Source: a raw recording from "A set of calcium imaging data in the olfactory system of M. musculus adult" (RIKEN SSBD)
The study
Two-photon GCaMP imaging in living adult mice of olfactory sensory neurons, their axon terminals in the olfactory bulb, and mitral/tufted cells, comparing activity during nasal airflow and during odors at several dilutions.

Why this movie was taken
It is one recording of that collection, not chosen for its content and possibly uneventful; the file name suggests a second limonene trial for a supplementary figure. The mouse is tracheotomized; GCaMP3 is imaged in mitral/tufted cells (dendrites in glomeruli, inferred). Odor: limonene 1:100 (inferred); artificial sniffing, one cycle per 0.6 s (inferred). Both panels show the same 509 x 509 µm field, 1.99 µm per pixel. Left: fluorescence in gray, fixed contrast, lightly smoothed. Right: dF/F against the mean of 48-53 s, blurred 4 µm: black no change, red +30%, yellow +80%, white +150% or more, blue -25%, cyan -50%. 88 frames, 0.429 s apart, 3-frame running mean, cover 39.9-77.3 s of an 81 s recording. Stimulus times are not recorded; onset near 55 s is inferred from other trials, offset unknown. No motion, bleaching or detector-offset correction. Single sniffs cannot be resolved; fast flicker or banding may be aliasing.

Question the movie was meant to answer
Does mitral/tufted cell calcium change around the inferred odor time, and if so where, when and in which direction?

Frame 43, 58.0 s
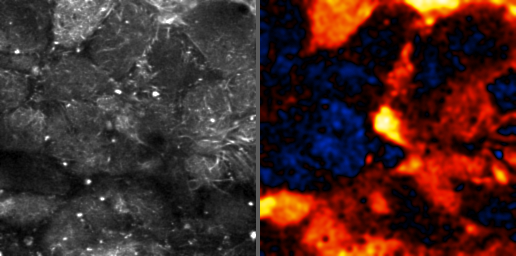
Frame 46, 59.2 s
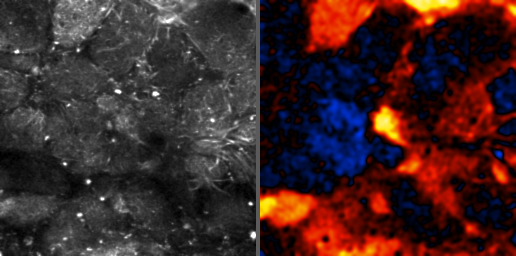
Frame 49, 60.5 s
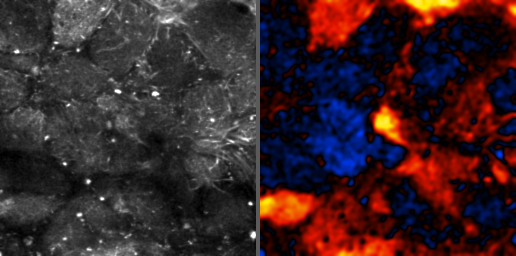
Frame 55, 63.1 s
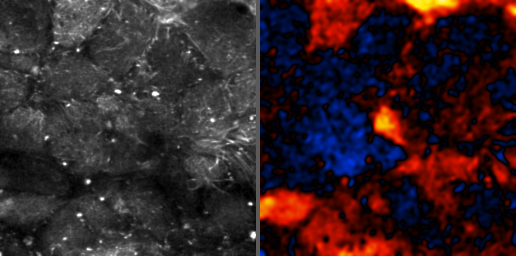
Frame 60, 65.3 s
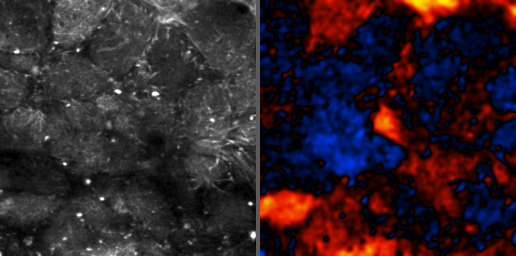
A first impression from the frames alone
The pocket inverts its sign: lowered during odor, raised after it, while its neighbours do the opposite or stay low. Seen: after a weak early rise the pocket goes below baseline by 58.0 s and stays near -7 to -8%. It rises after offset to about +11% by 70.9-71.7 s and is still raised at 77.3 s. It shares borders with the central patch (excited, then baseline) and the glomerulus left of centre (suppressed in both periods). Its rebound forms about 2 s after the abrupt collapse elsewhere, so it does not mirror the loss of excitation next door. Inference: a separate glomerular unit showing slow release from inhibition, post-inhibitory rebound, or returning airflow drive with raised gain. It is close to a mirror image of the upper-left glomerulus.

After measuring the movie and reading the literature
Small bulb unit dips during odor, then overshoots
In one mouse smelling limonene, one small spot in the olfactory bulb dimmed during the odor and became slightly brighter than before once the odor response ended in all three trials, while four other dimmed areas did not overshoot.

Tests the claim needs but which could not be run come first: there is no blank trial, second odor, z-stack, drug or second animal, and 0-39.9 s is not shown. Within one trial the overshoot is significant in 2 of 3.

The first reader noticed a dim pocket beneath the bright central patch that fell below baseline in odor and rose above it afterward. It is there, with the same signs in 3 of 3 limonene trials. In an area chosen only from the other two trials it falls to -10.7, -9.2 and -9.0% and then rises to +5.2, +5.9 and +3.1%; the gray panel agrees. A search of the whole field returns this one area, about 46 um across, and the same search within pre-odor time finds none.

The dip is firm and the overshoot modest. It exceeds every equally long pre-odor window, but brief pre-odor fluctuations reach similar heights, and against 40-48 s alone Limonene_3 gives only +2.0%.

Simulated lateral shift changes the pocket by under 0.3%. Scatter should fade with distance, yet both signs persist away from excited tissue. Focus drift was not measurable. Running mean and blur can smear timing and edges, but not make a lasting sign change.

Before odor the pocket fluctuates as a compact area, so I infer a small glomerulus or part of one. The simplest history is ongoing activity, suppression by limonene, and release with overshoot. Recovery begins with the general collapse (half-rise 68.6 s against 67.8-68.2 s for the patch) and finishes 0.9-2.6 s later, so the reader's 2 s delay is slowness rather than a late start. A brief early rise, perhaps partly scatter, keeps a masked excitation alive as a rival. Mechanism is untested.

The event is of a known kind. Tonically active mouse juxtaglomerular neurons inhibited by odor fire above prestimulus rate afterward in 4 of 7 (PMC3578271), and rebound in tufted cells is treated as established. The likely source paper could not be opened, so whether it plots this field is unknown.

What remains is a contrast. Of five suppressed territories, one overshoots. Depth-matched tissue in the adjoining left glomerulus stays at -6 to -7%. In this field, depth of suppression alone does not predict overshoot. Extrapolating the falling pre-odor trend would weaken the claim that the left glomerulus stays low, though not the difference between the two.

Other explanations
1. Slow excitation unmasked when suppression ends (about 20%). For: a 2-3% onset rise persists in the pocket 10-16 px from excited edges, where control tissue is already -2 to -5%; the lower-left glomerulus stays raised after odor (+11 to +15%). Against: no sign of excitation in the pocket during the odor plateau; subtracting 5% of the patch cancels the onset rise, so it may be scatter.
2. Return to a higher spontaneous or airflow-driven level, or a low reference phase (about 10%). For: pre-odor trend falls (-0.10 to -0.26% per frame) and the Limonene_3 overshoot shrinks to +2.0% vs 40-48 s. Against: the post mean exceeds every 16-frame pre-odor window in 3 of 3 trials.
3. Motion or focus drift (about 4%). For: common 0.3-0.5 px lateral shift from about 58 s; axial drift could not be tested. Against: similar shift in dip and overshoot windows, and a simulated shift changes the pocket by 0.1-0.3%.
4. Neighbor scatter, bleaching or display (about 3%). Against: overshoot is weakest beside excited tissue, both near neighbors are below baseline afterward, field median is only -0.6 to -0.9% after odor, gray panel agrees.

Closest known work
PMC3578271 (opened), nearest: two-photon calcium and loose-seal recording of mouse juxtaglomerular neurons. INHIBITED cells are tonically active, lower calcium during odor, and in 4 of 7 fire above the prestimulus rate after offset; 11% of 91 responding glomerular regions were INHIBITED and 2% OFF. Same: odor suppression with offset overshoot, not in every inhibited cell. Differs: juxtaglomerular cells of mixed type, rebound variable even within a cell; here mitral/tufted neuropil, same sign in three trials. Left as new: only an example at the level of one mitral/tufted unit beside a suppressed neighbor without overshoot.
PMC8059884 (opened, passages): suppressive glutamate signals on mitral/tufted dendrites, 7.2% of pairs purely suppressed, 3.5% biphasic; cites in vitro mitral rebound (Balu and Strowbridge). No offset overshoot in the passages read.
PMC8127944 (opened, passages): mitral/tufted glomerular imaging; widens its response window because inhibition induces rebound in tufted cells (cites Cavarretta 2018).
PMC11908152 (opened, passages): suppressed mitral/tufted glomeruli; no match for 'rebound'.
PMC13116878 (opened, passages): glomerulus-specific basal activity partly driven by airflow, allowing graded decreases; no overshoot in the passages read.
PMC7335155 (opened, passages): inhibitory receptor-neuron responses; no offset overshoot in the passages read.
PMC4219419 (opened, keyword search only): no match for offset or rebound.
PMC8275716 (opened, passages): inhibitory mitral/tufted calcium responses; no rebound in the passages read.

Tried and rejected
Lateral motion as cause (0.1-0.3% effect). Neighbor scatter as cause of dip or overshoot. Field-wide bleaching. ROI chosen to fit (leave-one-out). Chance search hit (pre-odor null searches find 0 blobs in 3 window pairs; these windows are shorter and hold no odor). Trial-to-trial baseline change explaining the post map (correlation 0.11 and 0.21). Split pre-odor maps agree between trials at 0.26-0.33 with SD 1.4-1.6%, post-odor maps at 0.85-0.88 with SD 4.4-4.8%; the nonzero null agreement means a small part of any slow change is shared.
Not used: linear extrapolation of the pre-odor trend. It inflates the pocket to +8.8 to +21.5% and lifts the left glomerulus to -0.3 / -2.3 / +5.7%. Extrapolating 15 s of trend this far is unreliable, but under it the left glomerulus would no longer be clearly low. The pocket stays above it by 3-24% in each trial. The across-trial p of 0.027 in a check used one ROI chosen on Limonene_1 and 2, so it is optimistic and is not relied on.
Untestable: dip-to-overshoot dose relation (three trials at one dose). Left open: onset rise as real excitation.
Processing: the running mean over 3 frames smears about 1 s, and the blur mixes about 4 um. They could blur timing and edges but not create an opposite-sign plateau lasting 7 s in a 46 um area. The excerpt hides 0-39.9 s, so the longer baseline is unknown. Unsubtracted offset affects size, not sign.

